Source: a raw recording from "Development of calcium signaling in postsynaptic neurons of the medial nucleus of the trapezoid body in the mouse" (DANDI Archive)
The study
The authors image calcium in MNTB neurons, auditory brainstem cells each driven by a giant glutamatergic synapse (the calyx of Held), in slices from mice aged one day to three weeks, spanning hearing onset at about day 12. Transmitter receptor agonists or trains of electrical stimuli are given.

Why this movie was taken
It is one of many recordings made to compare calcium signalling across ages; the same session includes 10 and 50 Hz files. It was not chosen for what it shows and may be uneventful. Here a slice from a female mouse at postnatal day 7 is stimulated at 100 Hz; stimulus times are not stored. Widefield GCaMP fluorescence brightens as calcium rises; genotype is not given. Left: fluorescence, fixed contrast, not corrected for bleaching. Right: dF/F against each pixel's running 40 s median after removing a linear trend (dark grey none, black -3.6%, white +10.8%), so slow or sustained changes are suppressed. Paired light and dark edges there suggest movement; bands or uniform shifts may be optical. Motion is uncorrected. There are 97 frames about 2 s apart (0 to 192.2 s), every second frame of raw frames 31-223 of 240, binned 4x4, so brief events may be missed. Scale and orientation are not recorded.

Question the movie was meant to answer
Does calcium in MNTB neurons at this age change with 100 Hz stimulation, and if so in which cells, when and for how long?

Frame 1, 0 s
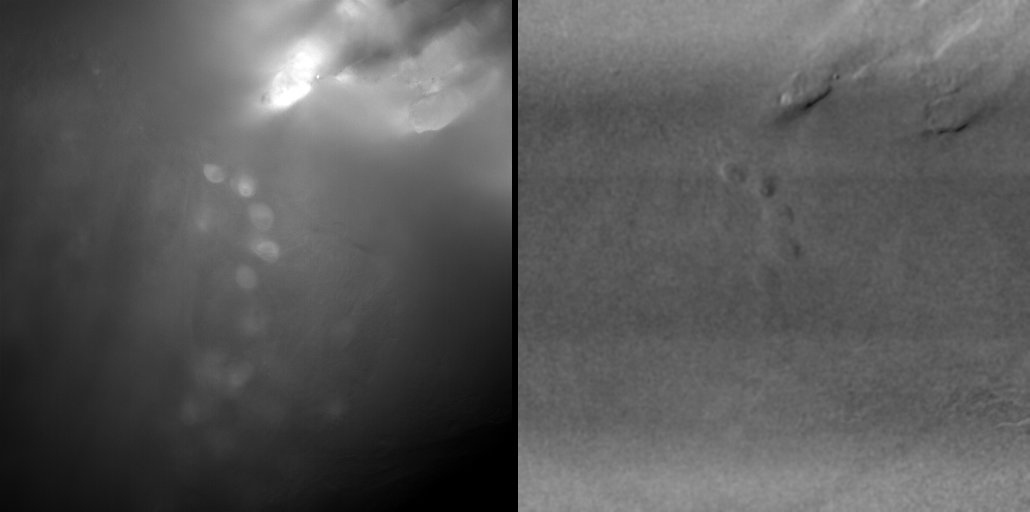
The cells in view are probably principal neurons of the MNTB: about five sharply focused round somata form a loose chain, with blurrier ones beyond it that probably lie deeper in the slice. Each normally receives one calyx of Held, whose glutamate drives it to fire and supplies sign-inverting glycinergic output to other auditory brainstem nuclei. At postnatal day 7, before hearing onset, the calyx is already strong but immature. From other work, presynaptic spikes release glutamate onto AMPA and NMDA receptors, and calcium enters the soma through NMDA receptors, some AMPA receptors and voltage-gated channels, while metabotropic receptors can add release from stores. Pumps, exchangers and buffers then clear it.

The 100 Hz train tests whether fast synaptic drive outpaces that clearance, so that calcium builds up and GCaMP brightens. A response limited to some cells could mean that only some input axons were recruited.

For now the neurons appear to be at rest. Their GCaMP signal outlines the somata, but none stands out above its running baseline; the faint light and dark rims in dF/F fit slight tissue movement. Uneven resting brightness probably reflects expression and depth as much as calcium. The very bright, irregular tissue nearby may be damaged or autofluorescent.

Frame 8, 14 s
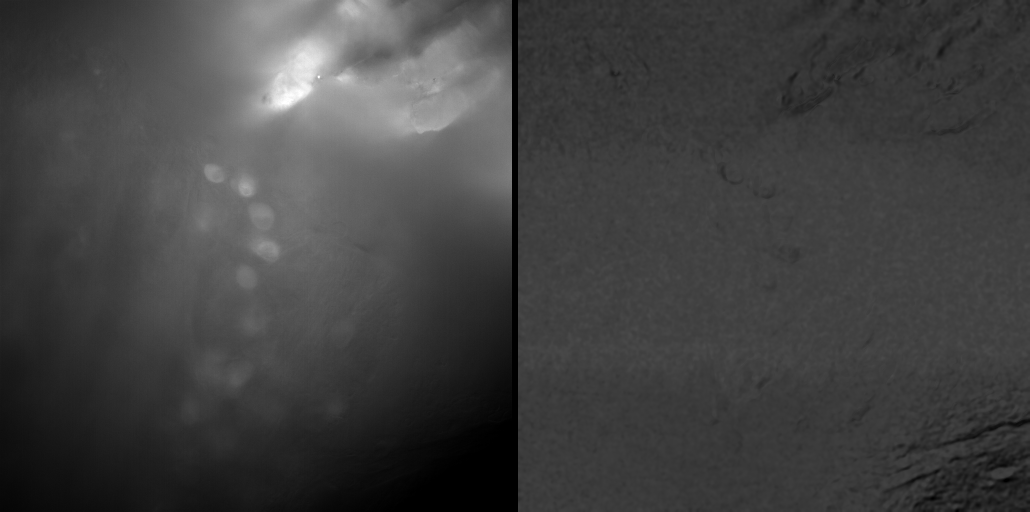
The neurons show no calcium response over these 14 s. The chain of somata keeps the same GCaMP brightness relative to one another, and no cell body brightens as a whole in dF/F. What they show instead are thin dark crescents on one side, matching dark edges along the bright tissue, so the slice is probably shifting or settling slightly rather than the cells losing calcium. The broad bands come and go between neighbouring frames and cross cells and background alike, so they are optical.

Either the 100 Hz train has not been given yet, or it has not raised calcium enough to outlast the 2 s between frames; isolated spikes could pass unseen. Quiet is plausible here: in intact animals before hearing, spontaneous bursts in this pathway start in the cochlea, which a brainstem slice normally lacks, so the calyces probably receive little patterned drive until they are stimulated.

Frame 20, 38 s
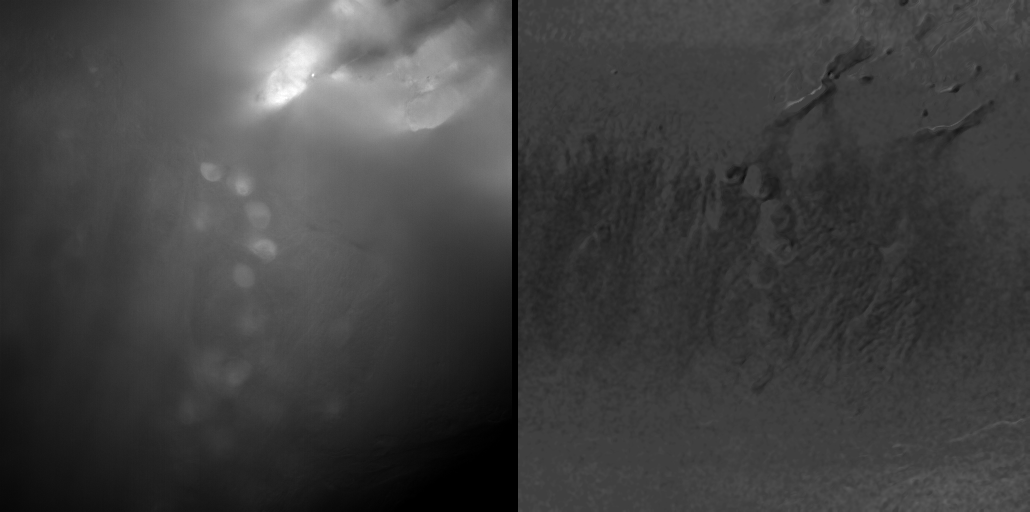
The neurons still give no convincing calcium response; what changed is where they sit. The somata of the chain keep their relative GCaMP brightness while all move together by about a fifth of a cell diameter, mostly between 26 and 34 s, and the bright tissue beyond them shifts the same way. From about 18 to 30 s each soma carries a dark crescent on one side, some with a pale opposite rim, which fades as the cells reach their new position. This strengthens the movement reading: calcium entry would brighten a whole soma rather than pair a loss with a gain.

By 38 s a few upper somata look paler than the darkened neuropil around them, but they sit near their own baseline, so the contrast probably comes from the optical band crossing the field. A small response there cannot be excluded. The drift may come from perfusion or relaxing tissue; nothing ties it to the 100 Hz train, and recruited calyces are not yet evident.

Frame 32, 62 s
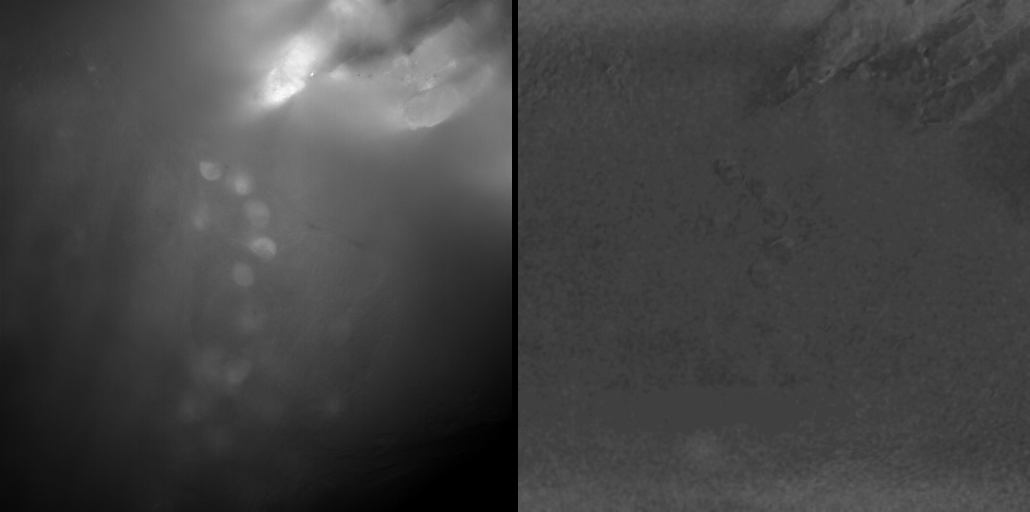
The neurons still show no clear calcium response to stimulation, and the slice seems to have settled. The chain of somata moved together once more by a small fraction of a cell diameter, mainly between 42 and 46 s, and each soma then carried a pale edge facing a dark one. From 50 s the cells hold position and dF/F is nearly flat, with only faint rims that change from pale to dark, probably from slight shifts or focus changes. The paleness of the upper somata at 38 s faded with the surrounding dark band, which favours an optical cause over calcium entry.

At 62 s a faint, diffuse pale patch appears among the blurred deeper cells beyond the lower end of the chain. It could be an out-of-focus neuron gaining calcium, but one weak frame near a brightened band is not enough; a real rise should persist or recur there. The sharply focused neurons show no matching whole-soma rise, so there is still no sign that their calyces have been recruited.

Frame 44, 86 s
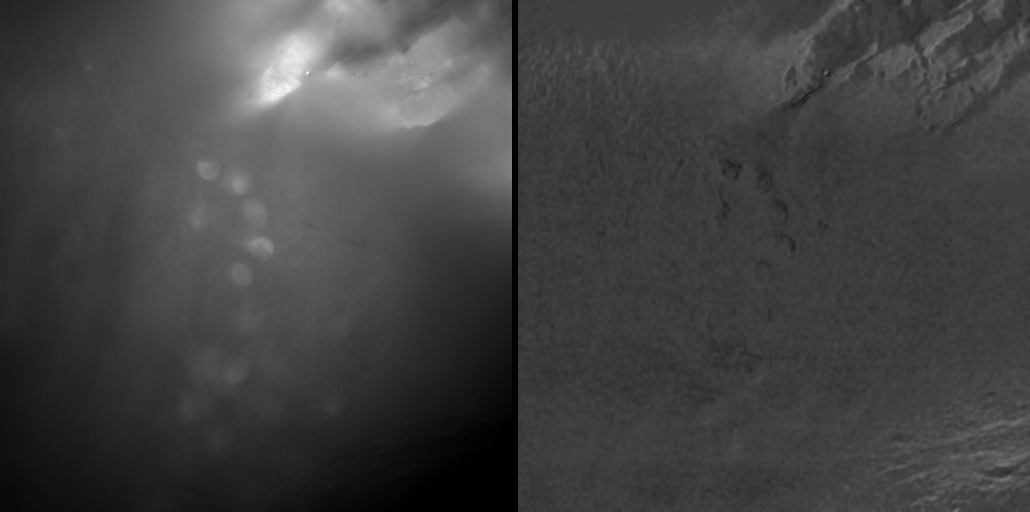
The neurons still show no calcium rise that can be assigned to the 100 Hz train, and the slice is moving again, so my earlier reading that it had settled was premature. From about 70 s the chain of somata creeps sideways by a small fraction of a cell diameter while keeping its relative GCaMP brightness. By 82 to 86 s several somata carry dark crescents on the side they are leaving. Relief-like edges sharpen in the bright tissue and in streaked, possibly fibre-rich tissue in the dim corner, where low baseline fluorescence exaggerates fractional changes. The uppermost soma is darker over much of its body at 86 s, probably from displacement and slight defocus rather than faster calcium clearance.

The diffuse patch among the deeper cells at 62 s returns wider at 64 s, only about half a percent above its surroundings, and at 68 to 70 s a broad paleness covers that end of the field before fading by 74 s. It never takes the outline of a cell and its borders change from frame to frame, so blurred light or a focus change explains it better than one neuron loading calcium. Brief or small calcium transients could still be hidden.

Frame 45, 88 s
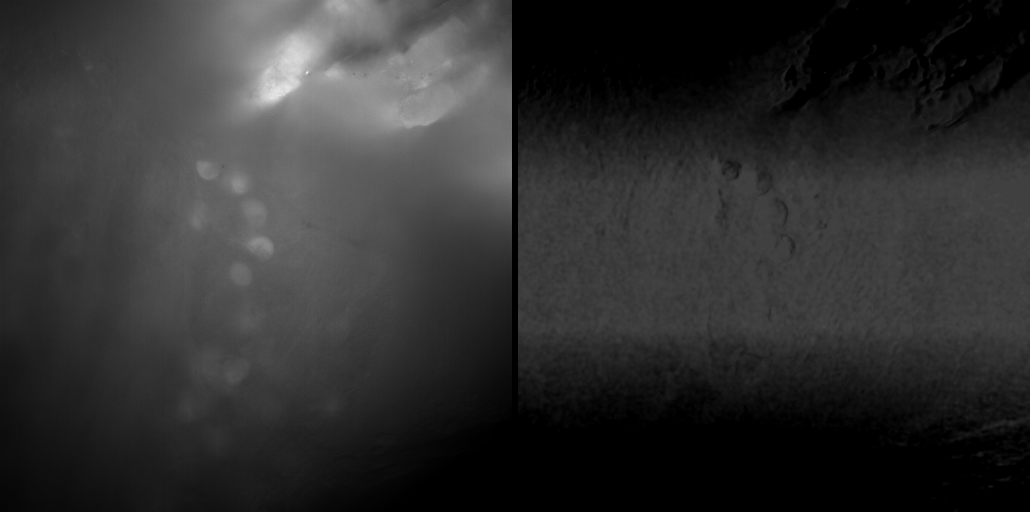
The neurons show no calcium response over these 2 s, and the sudden darkening of dF/F is not a fall in their calcium. It lies in straight bands across both ends of the field, covering deeper cells, the very bright tissue and the dim corner alike while sparing the middle, so brief uneven illumination or camera readout is the likely cause. Calcium clearance would follow the outlines of cells.

The sharply focused somata lie in the spared middle, where they can still be judged. None brightens as a whole, and they keep the dark crescents they had at 86 s, so the slice probably holds its shifted position. The uppermost soma now looks dark mainly around its rim, which fits displacement or focus better than a change in calcium. The deeper cells beyond the lower end of the chain fall within or near the dark band, so a small response there could be masked. Calyx recruitment by the 100 Hz train remains undemonstrated.

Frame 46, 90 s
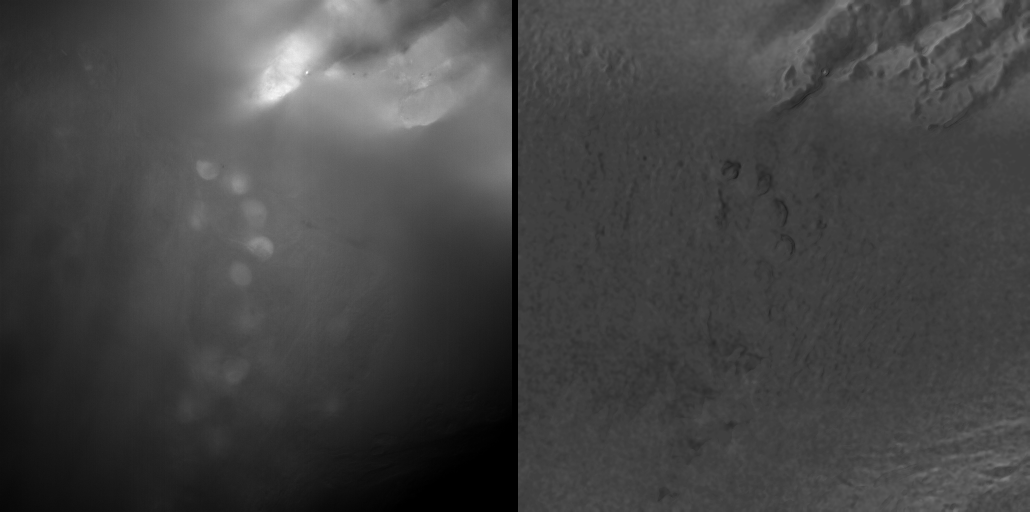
The neurons still show no calcium rise. The dark bands vanished within one 2 s step and dF/F returned to near baseline in cells and background alike, which confirms that the darkening at 88 s was optical and not a loss of cellular calcium.

The deeper cells beyond the lower end of the chain can now be judged again. None is pale: a few carry faint, patchy dark rims within a slightly darker surround, so the band was not hiding a response that lasted until now, although a transient confined to 88 s could have been missed. The focused somata keep the same one-sided dark crescents and their relative GCaMP brightness, and the relief in the bright tissue and the streaked corner also persists, so the slice is probably holding its displaced position. Slight defocus probably explains the deeper dark patches better than calcium extrusion. If the 100 Hz train has been given, it has left no lasting calcium load in these somata.

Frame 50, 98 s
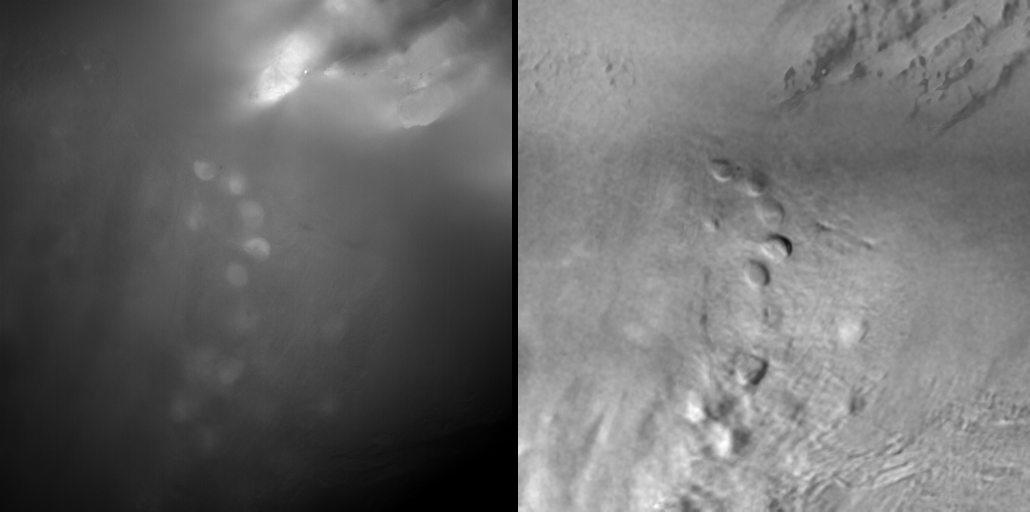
A calcium response is probably starting, first in the neuropil. At 96 s, with the cells still in place, the tissue between the somata is already about 2 to 3.5% brighter than at 94 s, although both ends of the field darken in an optical band. By 98 s it is up about 5%, and one deeper cell beside the chain has become a round, pale patch, up 7 to 8%. A train would drive calcium into fibres, calyces and dendrites together, and light scattered from out-of-focus cells would add to the haze. In comparable slices from other mice in this study, the same picture of a broad rise with a few brighter somata appears without obvious movement.

The neurons are also displaced abruptly between 96 and 98 s. The focused somata jump together by about a tenth of a cell diameter, each with a dark trailing edge; the deeper cells beyond the lower chain move about twice as far, while the very bright tissue hardly moves, so the slice deforms rather than shifting as a block. The paired patches among those deep cells are therefore partly displacement. The jump follows the first brightening, so a disturbance linked to stimulation is possible, but that is a guess. No focused soma yet rises clearly more than the neuropil around it.

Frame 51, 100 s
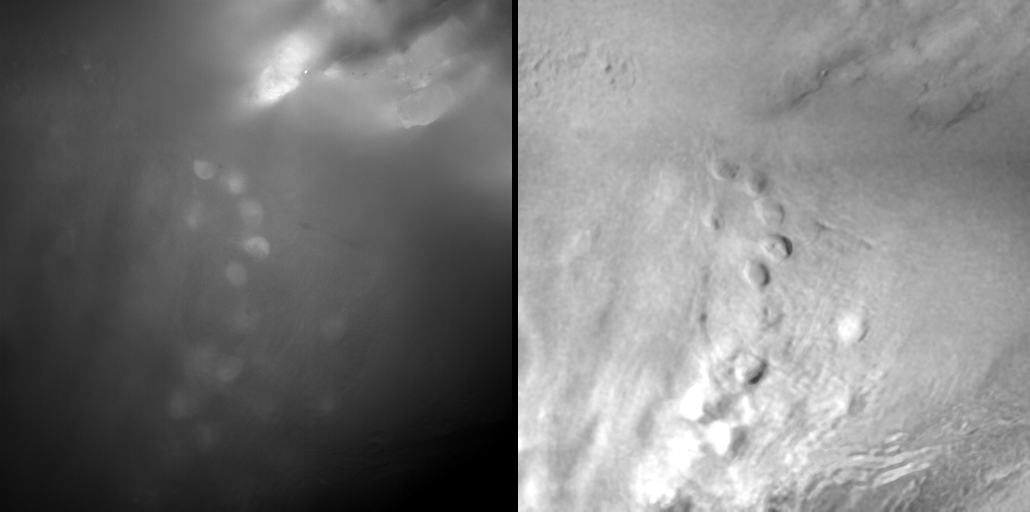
The calcium response reaches its peak in the frames sampled, in the neuropil and in part of the neuron group. The isolated cell beside the chain is now brighter across its whole body, about 10% above its level at 94 s against about 7 to 9% in the tissue around it. Following the cell as it moves does not remove this excess, so displacement is not its source. One deeper cell beyond the lower chain, up about 12%, also exceeds its surroundings; it moves more, and its blur makes the size of that excess less certain.

The broad rise, about 7% in the neuropil, probably combines calcium in fibres, calyces and dendrites with light scattered from out-of-focus somata; a focus or illumination change could add to it. The focused somata rise by about 6 to 7%, no more than the tissue around them, and keep their one-sided crescents, so most of them show no clear response of their own. If the 100 Hz train is responsible, it probably recruited only some calyces strongly enough for calcium entry to outpace clearance in their targets. Growth from 96 to 100 s fits accumulation during a train of a few seconds, though the stimulus time is not recorded.

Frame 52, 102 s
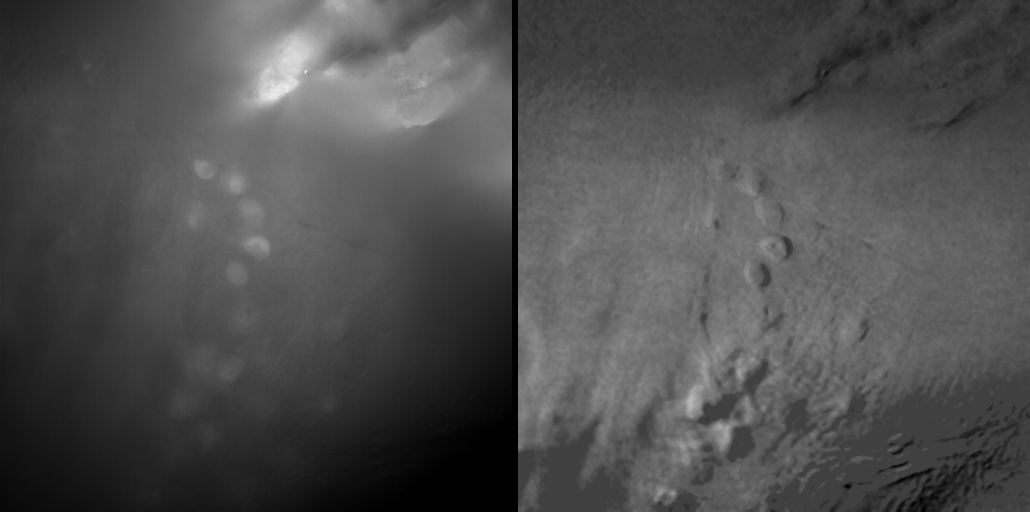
The calcium response is already subsiding. The isolated cell beside the chain has lost nearly all of its excess over the surrounding tissue within 2 s and keeps only a thin dark edge. Displacement does not explain this, since that cell and its neighbours stay close to their displaced positions; a brief local focus change remains possible. A short calcium load, cleared by buffers, pumps and exchangers once synaptic drive weakened or stopped, fits best.

The broad rise falls with it, from about 7% to about 3% in the neuropil, which stays above its level before the event. That shared time course suggests that calcium in fibres, calyces and dendrites contributed to the haze, while the darkening at both ends of the field crosses all tissue and is optical. The deeper cells also fall back from the top of the range but stay paler than their surroundings; they remain displaced, and that probably accounts for part of the remnant. The focused somata fall in step with the neuropil and still show no separate whole-body transient, consistent with, but not proof of, recruitment of only some calyces by the 100 Hz train.

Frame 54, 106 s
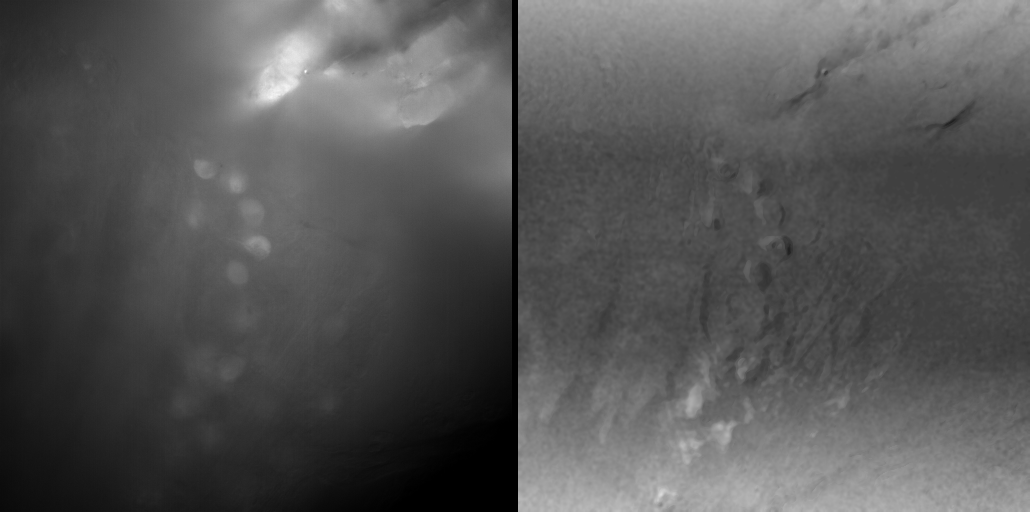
The calcium transient is over in the isolated cell beside the chain, and the neuropil has nearly recovered. The cell merges with the surrounding tissue by 106 s while still sitting in its displaced position, as expected if a short calcium load was buffered and extruded; recovery from a brief focus change is a weaker alternative. The neuropil between the cells has fallen to about 1 to 2% above its level before the event, a tail that fits slower clearance or the indicator's own decay. The new paleness at both ends of the field crosses neurons, bright tissue and dim corner alike, so it is optical rather than a second response.

The deeper cells differ: several irregular pale patches stay fixed through 106 s. Slow clearance or store release could sustain calcium there, but displacement into a new resting position fits at least as well, because the focused somata also hold their crescents. The focused somata still show no whole-body response beyond that of the tissue around them.

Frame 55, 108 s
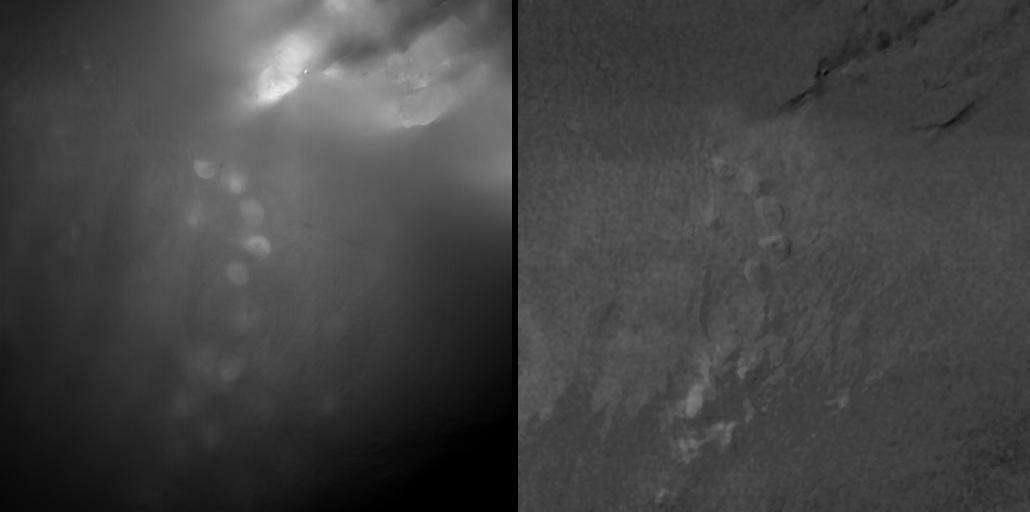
The neurons show no new calcium response over these 2 s. The paleness at both ends of the field disappears from cells, bright tissue and dim corner together, confirming that it was optical. The neuropil between the cells holds about 1 to 2% above its level before the transient, so its slow tail continues without renewed synaptic drive.

The deeper cells beyond the chain keep pale patches with the same irregular outlines. They look dimmer mainly because the background has dropped, so their fading is not evidence of calcium clearance. Their unchanged shapes and the focused somata's persistent crescents still favour displaced tissue, although a slowly cleared calcium load in some deep neurons remains possible. The isolated cell beside the chain shows no renewed whole-body rise. Its transient therefore remains a single event, of a kind the 100 Hz train would be expected to cause, though the stimulus time is not known.

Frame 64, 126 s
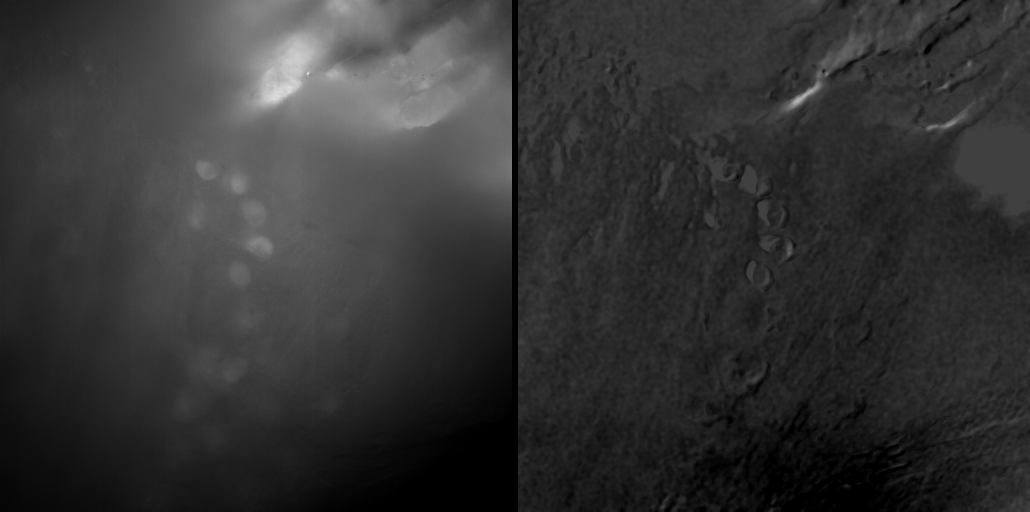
The neurons show no new calcium response, and the slice is on the move again. The deeper cells lose their pale patches, which weaken through 116 s and by 120 s have given way to darker, streaked tissue in and beside the same area. Slow calcium clearance could contribute to the early fading, but the later darkening extends into the dim corner, so displacement or focus probably explains most of it. The moving baseline also erases sustained changes, so their end cannot be timed as a recovery.

Between about 118 and 126 s the focused somata shift together by a small fraction of a cell diameter, gaining paired light and dark rims, while pale edges appear along the bright tissue. From about 116 s fluorescence also falls by some 3 to 5% in somata, neuropil and bright tissue alike. Such a field-wide fall points to illumination, focus or fluid above the slice rather than to shared calcium loss, although the neuropil's last decay after the transient at 100 s could have added to its start. The flat pale areas on one side of several somata only match their own baseline, so they are not calcium rises. No second response to a train is evident.

